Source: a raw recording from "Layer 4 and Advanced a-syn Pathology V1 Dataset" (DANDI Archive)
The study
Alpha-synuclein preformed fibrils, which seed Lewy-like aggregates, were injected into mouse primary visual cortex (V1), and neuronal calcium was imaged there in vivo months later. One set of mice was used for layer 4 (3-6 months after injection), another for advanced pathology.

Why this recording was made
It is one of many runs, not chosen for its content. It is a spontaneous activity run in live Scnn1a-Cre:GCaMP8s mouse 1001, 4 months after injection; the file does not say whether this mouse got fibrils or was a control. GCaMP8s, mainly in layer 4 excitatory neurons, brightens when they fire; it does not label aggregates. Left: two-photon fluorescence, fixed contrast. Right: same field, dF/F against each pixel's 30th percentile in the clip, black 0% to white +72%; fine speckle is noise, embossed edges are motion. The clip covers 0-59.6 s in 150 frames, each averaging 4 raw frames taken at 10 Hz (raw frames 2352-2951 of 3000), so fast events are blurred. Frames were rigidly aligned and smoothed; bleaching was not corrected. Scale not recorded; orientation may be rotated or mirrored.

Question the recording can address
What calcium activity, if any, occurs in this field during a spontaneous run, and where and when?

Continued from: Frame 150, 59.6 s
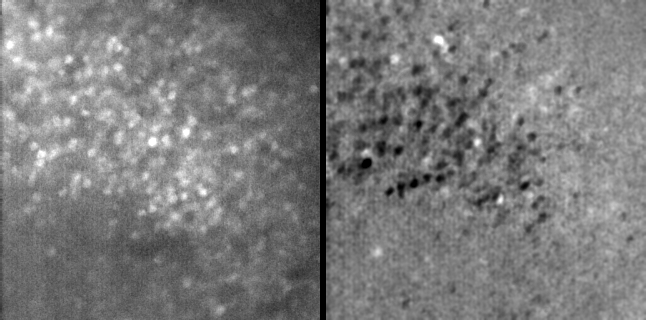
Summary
Layer 4 excitatory neurons in V1 generally receive thalamic input, excite one another and relay activity to layer 2/3, while inhibition keeps firing sparse. Spikes admit calcium, GCaMP8s brightens, and the signal fades as calcium is cleared. Here, scattered somata fired at staggered times, usually about five to twenty standing out at once (11 at 0.0 s). Some stayed raised for many seconds, probably through repeated spiking: the double soma for about 13 s early on, and a dense-cluster cell from about 42 s to the end. Selective bouts recruited several cells together, most clearly at 29.6-30.8 s, with smaller ones near 6.0, 10.0, 19.6-22.8, 38.0, 43.6 and 57.6 s. Lulls followed, as at 16.8-18.0 and 40.0-40.8 s. Brief field-wide rises recurred (0.8, 4.8, 6.0, 8.4, 10.0, 13.6, 26.4, 43.6, 53.6 s). Several, including 4.8, 8.4 and 10.0 s, came without detectable sideways movement and favour neuropil activity; others, such as 0.8 and 13.6 s, came with a small shift. At 59.2-59.6 s stray light probably raised the whole field equally, joined at 59.6 s by a probable depth shift.

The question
The movie answers this largely. Calcium activity clearly occurs during this spontaneous run: compact somata brighten at separate times, mostly in the densely labelled region, with a few in sparser tissue. The best evidence is cells that brighten or stay bright against a dark or falling background, at 4.4, 10.4, 22.8, 42.4, 44.4 and 50.0 s. The frames at 29.6-31.6 s best support firing clustered within about a second. Field-wide rises are larger in labelled tissue and accompany more active somata, so a neural part is likely, but soma patterns are also somewhat less stable during them, so movement is not excluded. The 59.2-59.6 s rise should not be counted as activity. Averaging hides spike timing and brief events, and the data cannot link any pattern to alpha-synuclein.

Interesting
1. Some neurons stay raised far longer than a single GCaMP8s transient, whose signal in mouse V1 halves in a median of 0.14 s after a stimulus ends (PMC10060165); the dense-cluster cell lasts over 17 s. Repeated spiking is likely (moderate confidence); slow calcium clearance or sick, overfilled cells are alternatives. Unaveraged 10 Hz traces, followed by targeted electrical recording, would test this. In another fibril model, layer 2/3 cells of somatosensory cortex were more active spontaneously (PMC8643497), so comparing fibril-injected and control mice would be worthwhile.

2. Bouts recruit scattered subsets, and some cells return: the upper soma near 22, 30 and 38 s, the lower-edge cell near 30, 38 and 44 s, and the cell below the upper soma near 20, 38 and 53 s. This could reflect recurrent ensembles or shared thalamic drive (low to moderate confidence). Testing co-activity across the full run against time-shuffled traces, then silencing thalamic input, would help separate these.

3. Field-wide rises often accompany selective firing, and rises of 8-13% also occur in another run from this mouse and in another mouse. Arousal or locomotion could drive both, or movement could mimic part of the rise (low to moderate confidence). Pupil, running and face recordings, a calcium-insensitive second fluorophore and three-dimensional motion tracking would distinguish them.

